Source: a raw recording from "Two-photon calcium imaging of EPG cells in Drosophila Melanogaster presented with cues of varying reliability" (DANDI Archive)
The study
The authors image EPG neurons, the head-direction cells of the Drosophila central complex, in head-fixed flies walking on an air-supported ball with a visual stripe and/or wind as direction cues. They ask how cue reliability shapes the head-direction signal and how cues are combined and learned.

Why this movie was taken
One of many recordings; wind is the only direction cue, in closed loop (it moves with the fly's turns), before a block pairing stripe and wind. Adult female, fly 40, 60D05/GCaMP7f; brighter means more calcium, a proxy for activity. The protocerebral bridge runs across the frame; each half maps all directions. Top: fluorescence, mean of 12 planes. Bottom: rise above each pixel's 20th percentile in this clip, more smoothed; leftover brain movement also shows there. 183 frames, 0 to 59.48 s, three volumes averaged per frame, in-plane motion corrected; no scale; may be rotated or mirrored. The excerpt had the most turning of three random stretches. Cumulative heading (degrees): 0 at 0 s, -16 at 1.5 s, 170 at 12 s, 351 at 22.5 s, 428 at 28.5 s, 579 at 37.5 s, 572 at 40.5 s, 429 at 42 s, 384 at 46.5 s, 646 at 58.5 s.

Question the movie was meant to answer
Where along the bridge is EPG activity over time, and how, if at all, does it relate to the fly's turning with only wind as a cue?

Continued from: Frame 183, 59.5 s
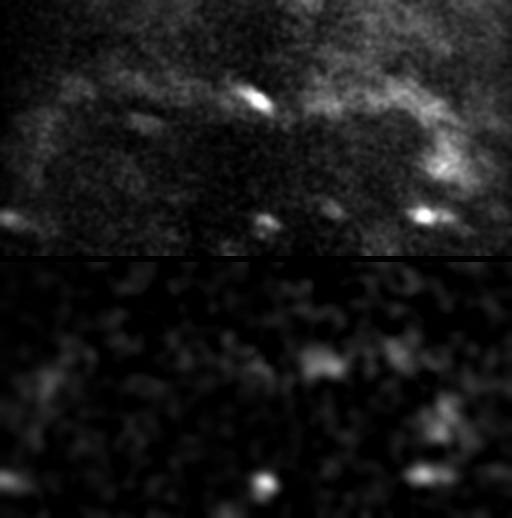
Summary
EPG neurons hold head direction as one bump of activity on the ellipsoid body ring, read out as two copies in the bridge. From other work, recurrent excitation and broad inhibition sustain it, PEN neurons push it during turns, and sensory input through ring neurons anchors it.

Here the bump started at the lateral tip of the brighter half. It travelled weakly around about one lap by 14.7 s, moved up that half's lateral arm by 18 s and stayed there until about 31 s, strengthening near 23.5 s. It circled again, wrapping to the tip by 37.6 s. From 38.6 s it backed across the bridge ends, brightened sharply at 41.2 s during a fast reversal, and drifted backward until about 49.7 s. It probably jumped forward near 50.5 s, paused, and was beginning to wrap, broad and weak, at 59.5 s. The dimmer half's copy usually moved compatibly but was often near background, and brain movement complicates the weak stretches.

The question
Partly. The bump usually moves in one direction during positive turns (4 to 6, 11 to 18 and 33 to 38 s) and the opposite way during the reversal (41.2 to 44.8 s, the clearest evidence). At times it also matches the turn's size, as from 15 to 18.6 s, when both moved about 70°, and it stays put when the fly pauses at 51 to 52.5 s. Over the minute, bump position relates to heading better than to time-shifted heading, but the offset wanders through about 180°. The bump barely moved while the fly turned steadily from 6 to 10.5 s (91°), from 22.5 to 28.5 s (77°) and from 54 to 58.5 s (146°), and it covered about 170° from 10.8 to 12.7 s and about 140° near 50.5 s with little turning. So it follows turning in steps, with a changing gain. A same-length clip of another fly with stripe and wind was no tighter, so the looseness cannot be assigned to wind. Without a no-wind comparison, wind anchoring cannot be separated from turning drive.

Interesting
1. The bump was weak and broad while travelling forward, but bright during the fast reversal, the only sampled turn above 45° per second. Speed alone is not enough, because it was also bright during slow turning from 23 to 31 s. In other work EPG peaks rose with turn speed and did not depend on turn direction (PMC5440168), so forward walking, or which glomeruli are active, may matter. Confidence is low to moderate, with one reversal. Test: regress amplitude on turning and forward velocity across flies, using a calcium-independent red marker to correct for depth movement.

2. The bump shifted backward from 38.6 s, before the sampled fast reversal, and kept shifting backward from 46.5 to 49.7 s, while the fly was already turning forward. This could be wind correcting an offset, slow catching up, or drift. Confidence in the shifts is moderate, in the cause low. Test: align them with full-rate heading, then repeat with wind off or suddenly displaced.

3. The two copies sometimes changed strength oppositely, notably from about 6 to 9 s. Unequal PEN or inhibitory drive to each half is possible, as is tilt in depth. Confidence is low. Test: compare both halves with the ellipsoid body, imaged simultaneously, during left and right turns, while silencing PEN neurons.

